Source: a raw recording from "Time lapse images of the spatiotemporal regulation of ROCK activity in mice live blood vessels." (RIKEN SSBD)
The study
Subcutaneous arterioles of living mice were imaged by two-photon microscopy before and after focal laser ablation. Mice expressed a FRET biosensor for ROCK, ERK or PKA, or a smooth-muscle calcium sensor; some received fasudil, hexamethonium, atropine or PBS.

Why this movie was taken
It is one of several ROCK recordings from PBS-injected mice (vehicle control), for comparison with drug-treated mice. One optical plane. Top: grey, total sensor fluorescence (structure, not activity); blue, second-harmonic signal of collagen or striated muscle (inferred). Bottom: FRET/CFP ratio over its baseline median, blue 0.8, cyan, green 1.05, yellow, red 1.3 (higher = more ROCK activity), dimmed where signal is weak, grey where a detector saturated. Many cell types carry the sensor. The ratio is uncalibrated and unreliable in burned tissue and flowing blood; focus or plane changes can shift it several percent. Oblique streaks in the lumen are probably moving blood cells. Field 166 x 41 µm, 0.324 µm/pixel; 39 frames, 5.01 s apart, 0-191 s. Frames 1-10 are baseline; 11-14 are black (no images). Ablation fell in this pause (inferred; site not given); imaging resumes at frame 15 (70 s). Smoothed; no motion or focus correction.

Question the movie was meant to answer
Do vessel shape and ROCK sensor ratio differ before and after ablation in a vehicle-treated mouse, and if so where and when?

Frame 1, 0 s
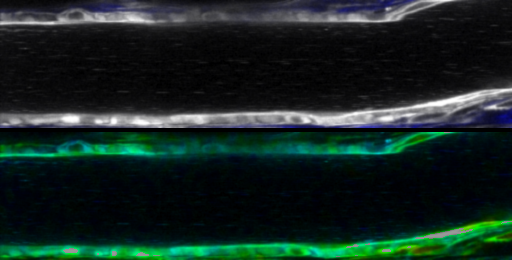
This is a living subcutaneous arteriole cut lengthwise by the optical plane, at rest before injury. Its endothelium lines the lumen, and smooth muscle cells wrap around it, so the compartments along each wall are probably muscle cells in cross-section. The bright inner edge may include endothelium and can't be assigned to one cell type, since many cells carry the sensor. Collagen probably gives the second-harmonic signal just outside the wall.

In arterial muscle generally, calcium activates myosin light-chain kinase, while RhoA-driven ROCK restrains myosin phosphatase. ROCK therefore keeps myosin phosphorylated and sustains tone at a given calcium level. Focal ablation will test whether injury, by direct damage, released mediators or nerves, raises ROCK activity and narrows the vessel. PBS leaves those pathways undrugged.

The arteriole is now open, with a lumen about 30 µm wide along its straight stretch and smooth walls that bend together at one end. Short streaks along its axis suggest blood is flowing. The sensor ratio lies mostly near or slightly below baseline. It is somewhat higher in the lower wall and in patches at the bend, but weak signal, saturation and mixed cell types make these differences poor evidence of local ROCK activation. One frame cannot show whether tone is steady.

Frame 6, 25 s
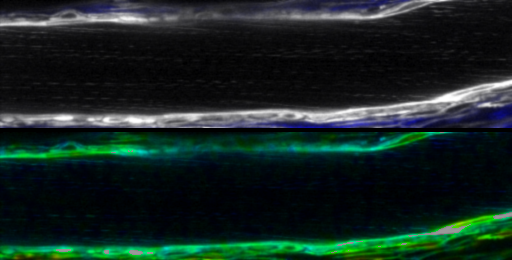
The arteriole keeps its resting calibre through these 25 s, with the straight lumen still about 30 µm wide and no local narrowing. Its smooth muscle is therefore holding a steady balance between contraction and blood pressure. At any one instant that balance could rest on calcium, ROCK or both, so stable width alone doesn't show how much ROCK contributes.

The wall does move. Its bend and landmarks slide a few micrometres along the vessel, mostly by 10 s, while the rounded cell profile in the upper wall flattens and the compartments look thinner and more stretched. Because these cells change together without the lumen closing, breathing, pulsation or a slightly different optical section is more likely than active contraction.

The ROCK sensor ratio rises slightly in part of the upper wall, and patches at the bend fluctuate as the section changes. Neither is convincing ROCK activation; this is the baseline variation that any response to injury must exceed. Axial streaks persist, consistent with continuing flow.

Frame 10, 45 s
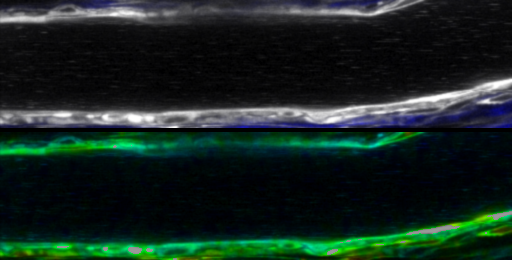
The arteriole finishes its baseline with resting tone essentially unchanged. Both walls shift together by about a micrometre, so the straight lumen stays close to 30 µm wide. With flow streaks persisting, this indicates a perfused vessel with no spontaneous constriction developing before injury.

At the bend, the cell compartments look broader at 30 and 40 s and thinner at 35 and 45 s, while nearby landmarks move back and forth. Smooth muscle would be unlikely to shorten and relax this way without changing the lumen, so breathing or pulsation carrying different parts of the wall through the optical plane is the better explanation. The thinning seen earlier was therefore probably not lasting stretch.

The ROCK sensor ratio creeps up across the readable tissue, about 2% since the start, and ends near 1.01 in both straight walls. A drift this small and widespread, with no change in width, is more likely movement or sensor drift than ROCK activation. As both walls shift, cells outside the lower wall enter the plane with patches above 1.15, so a high ratio there exists before injury. Steady tone could still depend on constant ROCK activity, which a ratio normalised to its own baseline can't reveal.

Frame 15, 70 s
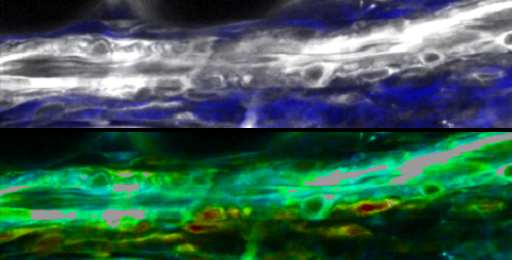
The arteriole appears to have constricted almost to closure during the 25 s without images, which probably contained the ablation. Its open 30 µm lumen is replaced by a slit about 5-7 µm wide in the straight stretch, with no clear lumen farther along. The wall is now thick and bright, rounded cell profiles crowd its edges, and collagen lies close on both sides, as expected if smooth muscle shortened around the vessel and drew tissue inward. Axial streaks are no longer evident, so flow has probably fallen.

In the middle stretch, the lower wall looks grainy and broken up, with bright flecks and a low ratio. This may be where the laser struck, although the target isn't recorded.

Few landmarks match the baseline, so the plane has probably moved as well. An off-centre cut would exaggerate both the narrowing and the thick wall.

The ROCK sensor ratio in readable straight wall is about 0.98-0.99, slightly below baseline. It is high only in patches at the lower wall margin and in cells outside it, where cell type is uncertain, and saturation hides the brightest wall. Constriction may therefore have begun through calcium and myosin light-chain kinase, but an earlier ROCK pulse could have been missed.

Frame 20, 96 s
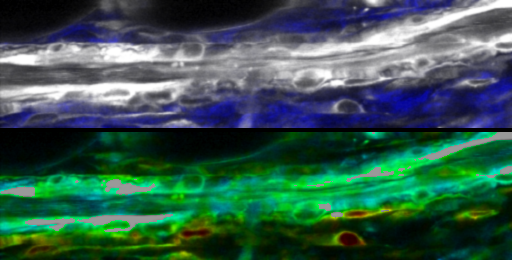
The arteriole stays constricted, so its smooth muscle is probably still generating force, with no sign of lasting relaxation. The straight lumen widens to about 10 µm at 75 and 80 s, then returns to roughly 6 µm by 85 s and holds there, while the middle stretch and most of the bend keep no clear lumen. Brief relaxation or a pressure pulse could open it this way, but wall profiles change at the same time, so a more central cut is equally plausible.

Cell-sized shapes inside the wider lumen suggest blood is present and may be moving slowly. The axial streaks from 85 s could mean flow or endothelium cut obliquely, so perfusion remains uncertain.

The ROCK sensor ratio in readable wall stays near or slightly below baseline, so sustained narrowing comes without a detectable ROCK rise here. The strongest signal lies in cells outside the wall; one becomes a rounded, high-ratio profile by 90 s, probably because the plane shifted.

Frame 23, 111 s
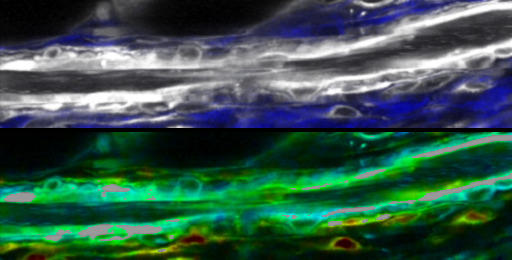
The arteriole remains constricted, but an open lumen now shows through the bend. It appears first at the far end by 101 s and extends toward the middle by 111 s, reaching about 9-10 µm wide. Fine axial streaks inside it suggest blood cells are moving, so some perfusion probably persists or has returned.

Relaxing smooth muscle could reopen the bend this way. However, the vessel's outer border there hardly widens, while rounded profiles in the lower wall give way to elongated ones and the wall edges sharpen, so a more central cut probably explains much of it. The earlier lack of a lumen at the bend therefore probably overstated its closure. The straight lumen holds near 7-8 µm, and the middle stretch still has no clear lumen, through tighter constriction or an off-centre cut.

The ROCK sensor ratio stays near or below baseline in most readable wall. A modest rise along the inner lower wall at the bend borders saturation and newly exposed lumen, so it isn't convincing activation. High-ratio cells outside the wall persist.

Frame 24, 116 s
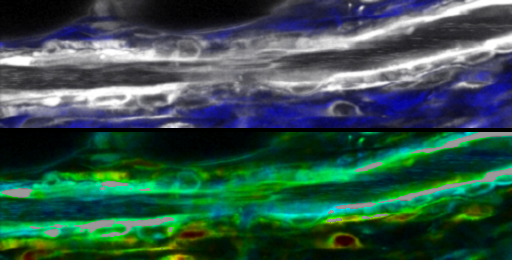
The arteriole holds its constriction, so its smooth muscle is probably keeping up force rather than relaxing. The straight lumen stays near 8 µm while both its walls shift the same way by about 1-2 µm, which suggests the whole vessel moved. The bend keeps its opening, about 10 µm at the far end and 8 µm nearer the middle, with fine streaks again consistent with flow. The middle stretch still has no clear lumen, only lengthwise strands that could be obliquely cut wall or a pinched lumen.

The ROCK sensor ratio stays near or below baseline in most readable muscle wall. A thin layer outside the straight upper wall, perhaps adventitial cells, sits about 5% above baseline. It shows no net rise across this interval even though hollow profiles sharpen in the opposite wall. In the rounded cell outside the bend, the highest ratio fills the dim interior, perhaps a nucleus with little sensor, where the display reaches its limit. The brighter rim is lower, near 1.18, so the extreme interior value is weak evidence of ROCK activity.

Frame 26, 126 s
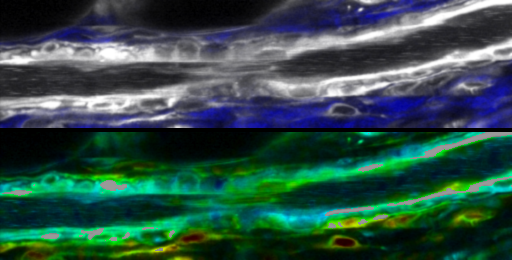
The arteriole opens partway in its straight stretch, the clearest widening here since 80 s. Both walls shift the same way by 121 s, with the lumen about 8-9 µm wide. By 126 s their inner edges move apart, leaving about 10-11 µm, just over a third of resting calibre.

Smooth muscle may be starting to relax under blood pressure: the walls look thinner while their outer borders move less, as expected if muscle spreads around a wider lumen. A more central cut could look the same, and rounded profiles now line the upper wall, so relaxation isn't established. The middle stretch keeps its lengthwise strands, while axial streaks still suggest flow.

The ROCK sensor ratio stays near or below baseline in most readable muscle wall, including lower wall no longer saturated. Its clearest change is a local fall: the lower wall between the middle stretch and the bend drops from about 0.95 to 0.92 over these 10 s. Falling ROCK activity, damaged or bleached sensor, or a different layer in the plane could lower it. The layer outside the upper wall thins and eases by about 1%, and the small inner-wall rise at the bend has gone by 121 s, so neither supports sustained activation.

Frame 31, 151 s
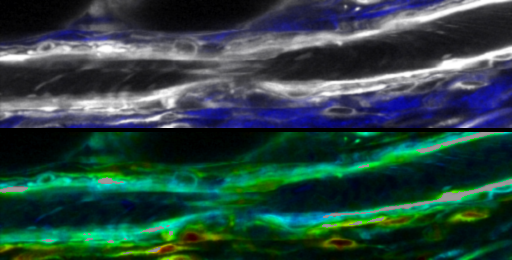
The arteriole eases its constriction in steps, probably as muscle force yields to blood pressure. Its straight lumen dips back to about 9 µm at 131 s, then reaches about 12 µm by 136-141 s and 13 µm by 146-151 s, and the bend opens similarly. This is still under half of resting calibre. At 151 s the lower wall and the rounded cell outside the bend flatten together, so tissue moved during that scan.

The middle stretch keeps its strands between two open lumens. A persistent tight segment, perhaps near the injury, or an off-centre cut could explain that.

Fine axial streaks persist through 146 s, then give way to longer oblique ones, which means slower blood because a streak's slope depends on cell speed (PMC6610068). In the straight stretch they lean opposite to the sloping trails seen beside the wall before injury, while at the far bend they keep the usual lean. Blood therefore probably slowed and briefly ran backwards, as a stiff upstream pulse or compression by tissue movement could cause; tissue motion during the scan may add to the tilt.

The ROCK sensor ratio stays near or below baseline in most readable muscle wall and near 0.91 in lower wall beside the waist. The layer outside the straight upper wall falls from about 1.04 to 1.01, and the inner-wall rise at the bend stays absent, so neither supports sustained ROCK activation.

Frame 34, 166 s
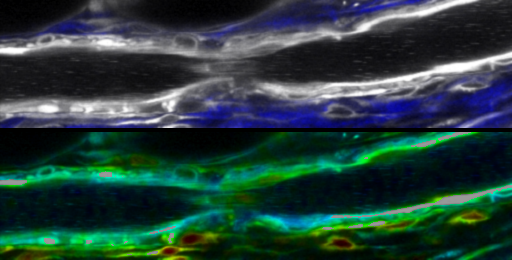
The arteriole now relaxes more clearly: muscle force is probably falling, letting blood pressure stretch the wall. The lumen widens to about 16 µm in the straight stretch, 14-15 µm just beyond the waist and 17-18 µm at the far end of the bend, roughly half of resting calibre or slightly more. Its walls thin and separate while the same ring-shaped profiles in the upper wall stay recognisable and move outward by about 2 µm, so a shifted plane is a weaker explanation than before.

Flow probably recovers too. At 156 s trails in the straight stretch lean the usual way again, and by 161-166 s short axial dashes return, like those before injury, as expected if blood cells cross the scan quickly through a less resistant vessel. Dashes on both sides of the waist suggest it still lets blood through, unless side branches lie out of view.

The middle stretch remains a waist of fading strands, and the bright inner lining of its lower wall is interrupted by a dim gap of about 6 µm. This favours local damage with persistent constriction, although grazed wall could also give strands.

The ROCK sensor ratio stays near or below baseline in most readable muscle wall, with no clear further drop in this interval, and remains lowest, near 0.91, in lower wall beside the waist. The faint rise among the strands is too dim to trust.

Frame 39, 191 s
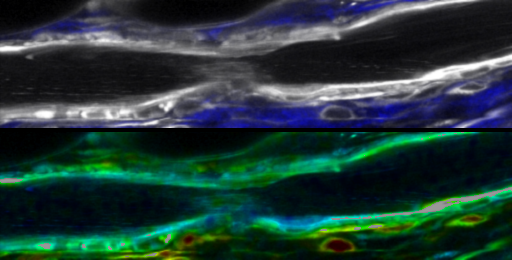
The arteriole finishes relaxing to a plateau, so muscle force has probably reached a new balance with blood pressure. The straight lumen reaches 19-20 µm by 181-186 s and stops there, about two thirds of resting calibre; it is about 17 µm just beyond the waist and 20-21 µm at the far bend. Ring-shaped profiles in the upper wall move outward by 2 µm or more up to 181 s. At 191 s they blur and move back in by about 1-2 µm, so a shifted plane may affect the final width.

The middle stretch opens a little too, yet its inward-bulging lower wall remains and its strands thin to a faint haze. Locally stronger constriction or damaged wall could explain this, as could an oblique cut. Long oblique streaks at 186 s suggest blood slows briefly, without reversing, before short dashes return. These streaks lie on both sides of the waist, so it is probably open.

The ROCK sensor ratio falls slightly in the upper wall toward the bend, and the strands' faint rise disappears, but both accompany the section change. Lower wall beside the waist stays near 0.91. Recovery remains incomplete when recording ends, and this vehicle-treated vessel's large constriction has shown no convincing sustained ROCK rise in readable muscle wall.

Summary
An arteriole sets its bore by balancing smooth muscle force against blood pressure. Calcium-activated myosin light-chain kinase generally starts contraction, and ROCK sustains it by restraining myosin phosphatase (PMC5322222).

From 0 to 45 s this perfused vessel held steady tone, with a lumen about 30 µm wide and only small passive movements. By 70 s, after the imaging gap that probably contained the ablation, the lumen was a slit about 5-7 µm wide. The wall had thickened and collagen lay close on both sides, as expected from strong contraction, although a shifted plane probably exaggerated the closure. Apart from a brief widening at 75-80 s, the straight stretch stayed near 6-9 µm until about 121 s, while streaks in the bend by 111 s suggested some flow.

Widening began around 126 s, reached about 13 µm by 151 s, when flow probably slowed and briefly reversed, and became clearer relaxation by 166 s (about 16 µm). From 181 s the straight lumen levelled off at 19-20 µm, about two thirds of resting calibre, but the waist remained narrow. The ROCK sensor ratio in readable muscle wall stayed mostly near or slightly below baseline.

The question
The movie answers this partly. Vessel shape clearly differs: the 0 and 70 s frames show marked narrowing along the whole visible segment, and 166-191 s show incomplete recovery with a persistent waist. Five other recordings from this series (three vehicle, one untreated, one fasudil) also narrow to a slit in most of the visible segment in the first image after the gap, which supports true constriction here. The exact widths are less certain because the plane moved.

The ROCK sensor ratio shows no convincing sustained rise in readable muscle wall. Its clearest change is a local fall, to about 0.91, in lower wall between the waist and the bend. High values lie mainly in cells outside the wall, where similar patches were already present before injury, so they can't be called a response. An early pulse may fall in the gap, and saturation hides the brightest wall. Constriction without detected ROCK activation therefore doesn't show that ROCK is unnecessary. The ablation's own effect also can't be separated from other events in the gap.

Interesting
1. The waist keeps its inward-bulging lower wall while both neighbouring lumens widen (151-191 s). The wall there is grainy from 70 s, its bright inner lining later shows a gap of about 6 µm, and the wall beside it falls from about 0.99 at 106 s to 0.91 by 141 s and stays low. Other recordings show low-ratio tissue at the injury, so this is probably the injury site, with damaged or still contracted muscle and perhaps lost sensor function. I am fairly sure the waist is real, but less sure of its cause. Recording the target, taking z-stacks and staining for damage afterwards would test this.

2. Cells outside the wall keep a high ratio from 70 to 191 s, strongest in one cell's dim interior. They could be adventitial fibroblasts or immune cells with higher ROCK activity, or the signal could come from weak expression or autofluorescence. Similar patches before injury, here and in another vehicle recording, suggest a standing feature of these cells. My confidence in a ROCK difference is low. Cell-type markers, a FRET-dead sensor and the same cells imaged before injury would help.

3. The muscle relaxes after 126 s while the ratio in the straight upper wall is only about 2-3% lower than during constriction, a fall that plane shifts could produce. Falling calcium may drive recovery, or the sensor may miss small changes in ROCK. I am fairly sure of the relaxation, but its mechanism is a guess. Calcium imaging with phospho-myosin measurement, and fasudil given during constriction, would test it.

